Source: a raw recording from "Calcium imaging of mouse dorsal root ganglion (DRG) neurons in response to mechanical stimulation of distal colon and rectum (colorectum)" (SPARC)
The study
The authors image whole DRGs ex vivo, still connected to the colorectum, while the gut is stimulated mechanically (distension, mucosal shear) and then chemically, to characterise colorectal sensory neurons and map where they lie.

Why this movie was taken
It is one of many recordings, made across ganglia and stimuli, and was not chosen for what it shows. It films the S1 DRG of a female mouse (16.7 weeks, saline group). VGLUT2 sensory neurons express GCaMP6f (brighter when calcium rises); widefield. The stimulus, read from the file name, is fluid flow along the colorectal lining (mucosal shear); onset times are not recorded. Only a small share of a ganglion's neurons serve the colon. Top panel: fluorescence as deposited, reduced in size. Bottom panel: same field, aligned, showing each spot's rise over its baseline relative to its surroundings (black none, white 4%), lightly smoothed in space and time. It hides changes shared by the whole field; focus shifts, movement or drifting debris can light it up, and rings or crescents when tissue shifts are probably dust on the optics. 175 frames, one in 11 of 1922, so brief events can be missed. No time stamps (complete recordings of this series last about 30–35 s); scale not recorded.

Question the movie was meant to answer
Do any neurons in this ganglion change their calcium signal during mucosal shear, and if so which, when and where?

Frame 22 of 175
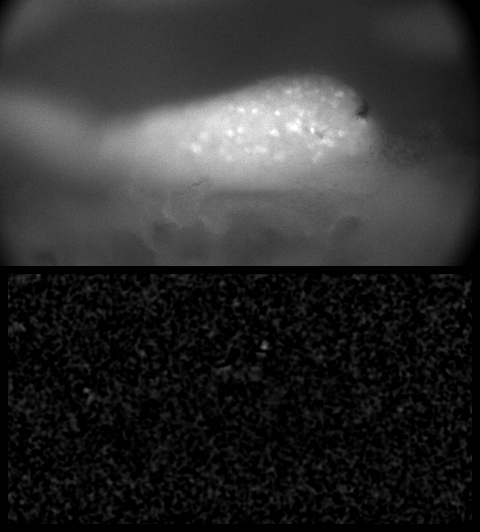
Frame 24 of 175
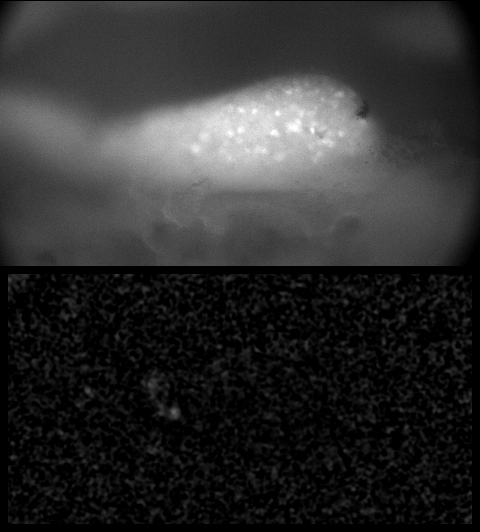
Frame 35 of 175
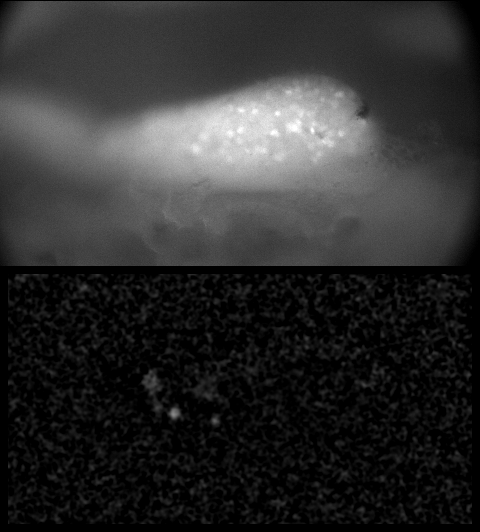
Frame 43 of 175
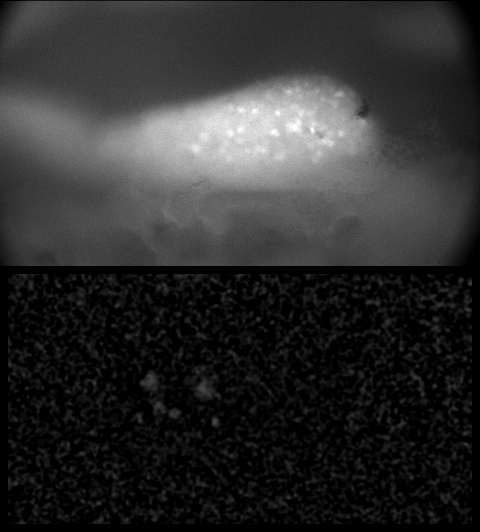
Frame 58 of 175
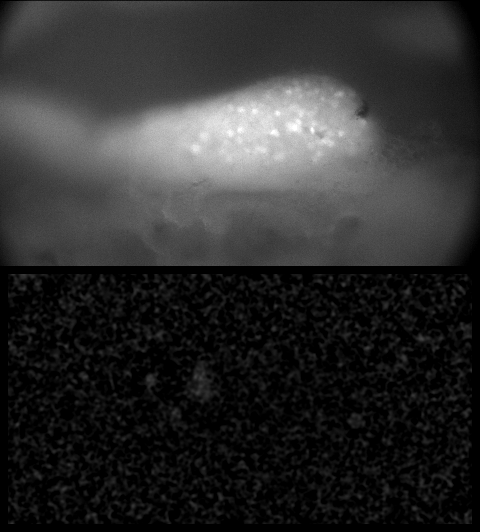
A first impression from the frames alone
Two taper neurons start together early, and one gives a long, declining response. Seen: a compact, fixed, rounded spot rises from nothing within about two sampled frames (clear at 24, bright at 25 to 30, near the top of the 4% scale). It stays raised through frame 40 and falls unevenly. The blurred upper-margin cell starts with it. From the notes: both begin at nearly the same point in another shear recording and follow pressure steps in distension recordings. Established: S1 afferents answering both distension and shear were absent from a large sample [PMC6513768]. Inference: either such bimodal afferents exist here, or flow also stretches the wall and these are stretch afferents.

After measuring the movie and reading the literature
Two distension-sensing neurons fire when gut flow starts
In one mouse, two nerve cells in a sacral ganglion that respond when the gut is distended also fired within about two samples of the start of fluid flow through it, in both flow recordings; because the tissue shifts at the same moment, they may be sensing stretch and not the rubbing of fluid on the lining.

What decides the mechanism cannot be run here: there is no luminal pressure record, no no-flow trial and no opened gut. What can be counted is the response itself.

Two cells in the taper of this S1 ganglion start together, as the first reader said. Cell A rises from baseline at frame 22 to a peak of 2.41% at 28 and falls unevenly to baseline by 68; blurred cell B half-rises one sample from A and lasts until 63. They have the two largest onset steps of any site in both flow movies of this ganglion, 2 of 2. The rises are present in raw fluorescence with and without alignment, far above random ganglion discs, so display processing and motion did not make them.

The tissue itself gives a stimulus clock. It shifts at frames 22-23 and 142 in the main movie and at 21 and 131 in lyr1_3. Both cells half-rise one to two samples after the first shift. In three distension recordings B follows 12 of 12 epochs, including the first, lowest step each time. A follows 8 of 12; in the other four it was already firing. A is also spontaneously active, and its timing alone is only modestly unusual. B is the stronger case.

By the laboratory's criterion, cells answering flow and all distension steps are muscular-mucosal. Its 2019 survey found none among about 66 S1 afferents, though the class is established in the mouse pelvic nerve, whose somata lie in L6-S1. One ganglion in one mouse does not overturn that survey.

Nor is shear shown to be the stimulus. In lyr1_3 flow onset moves the ganglion 0.62 pixels, settling to 0.35, in the same direction as the first distension step at 1.1-1.2, and B fires only during that overshoot. Low-threshold stretch afferents loaded as the valves open is therefore the favoured inference, at about 55%. Evidence against is real: B tracks an overshoot in only one of two flow movies, lasting 40 samples in the other, where stabilisation hides displacement; A bursts again later without matching displacement; and fading proves nothing, since B also fades under sustained distension. True bimodal afferents remain at about a third.

One correction matters for any count: lyr2_2-S, listed as shear, has four on/off epochs timed like distension and is almost certainly a stabilised distension recording. A flow movie from a second mouse was inconclusive.

The observation is confirmed; both of the first reader's alternatives stand, with stretch modestly favoured. Pressure recorded during flow, or a pinned open gut, would decide.

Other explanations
1. True muscular-mucosal afferents (shear plus distension) in S1, about 32%. For: by the lab's operational criterion B fits fully (12 of 12 epochs, 2 of 2 flow) and A largely; they answer in main for longer than the one visible overshoot. Against: flow and loading start together; B is brief in lyr1_3. Not excluded.
2. Traction on nerve or ganglion, or another pelvic organ, about 7%. Not testable here.
3. Motion, focus or processing artefact, about 3%. Against: persists after alignment (residual at most 0.004 px), without alignment, and as compact blobs. Focus change was not measured independently.
4. Chance overlap with ongoing firing, about 3%. For: A is spontaneously active; circular-shift ranks per movie are only 0.017-0.109 for A and 0.006-0.097 for B, weakened by four true epochs in the distension movies. Against: in the flow movies the ranks are 0.023 and 0.017 (A), 0.017 and 0.006 (B), and B crosses noise level only around flow onset. Neighbours C and D do not lock consistently (C p=0.040 in one movie).

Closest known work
Nearest: PMC6513768 (opened). Same lab, stimuli and criterion; 791 afferents, of which 8.3% (about 66) were S1 and none of those muscular-mucosal; 18.4% of L6 were. Left as new: at least one S1 cell (B), probably two, answering both stimuli in one female mouse, and tissue displacement at flow onset coinciding with the response. 
PMC7991386 (opened): same method and class definition, lumbosacral data pooled. 
PMC6288476 (opened): review; muscular/mucosal afferents are an established mouse pelvic class, with pelvic somata in L6-S1 ganglia, so an S1 example is not surprising. 
PMC3791392 (abstract only, a check, not opened): stretch-activated spinal afferent endings in mouse colon. No retrieved title or abstract tests flow-onset stretch as a confound of shear classification; this is a limited search.

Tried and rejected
My first draft said both cells follow every distension epoch; the epoch count shows this holds for B (12/12) but only 8/12 for A. It also used fading during flow as evidence for stretch; B fades during sustained distension too, so this was dropped.
An off-response of A: A fires soon after flow ends in lyr1_3, but in main it starts rising about 138, before the shift at 142, so this is not established.
Phase correlation missed sub-pixel motion; gradient registration replaced it. 
Treating lyr2_2-S as a shear replicate: rejected, since A, B and E show four epochs and tissue jumps timed like the distension movies. '-S' probably marks stabilisation: zero borders occur in 3 of 4 -S files and 0 of 2 non-S files. 
Processing: the display panel is smoothed, rectified, aligned and keeps one in 11 frames. It could blur onset by about a sample and hide brief events or decreases, but cannot have produced the rises, which are in the unsmoothed raw panel. Widefield imaging could merge overlapping cells at B. Full-rate latency could not be tested.

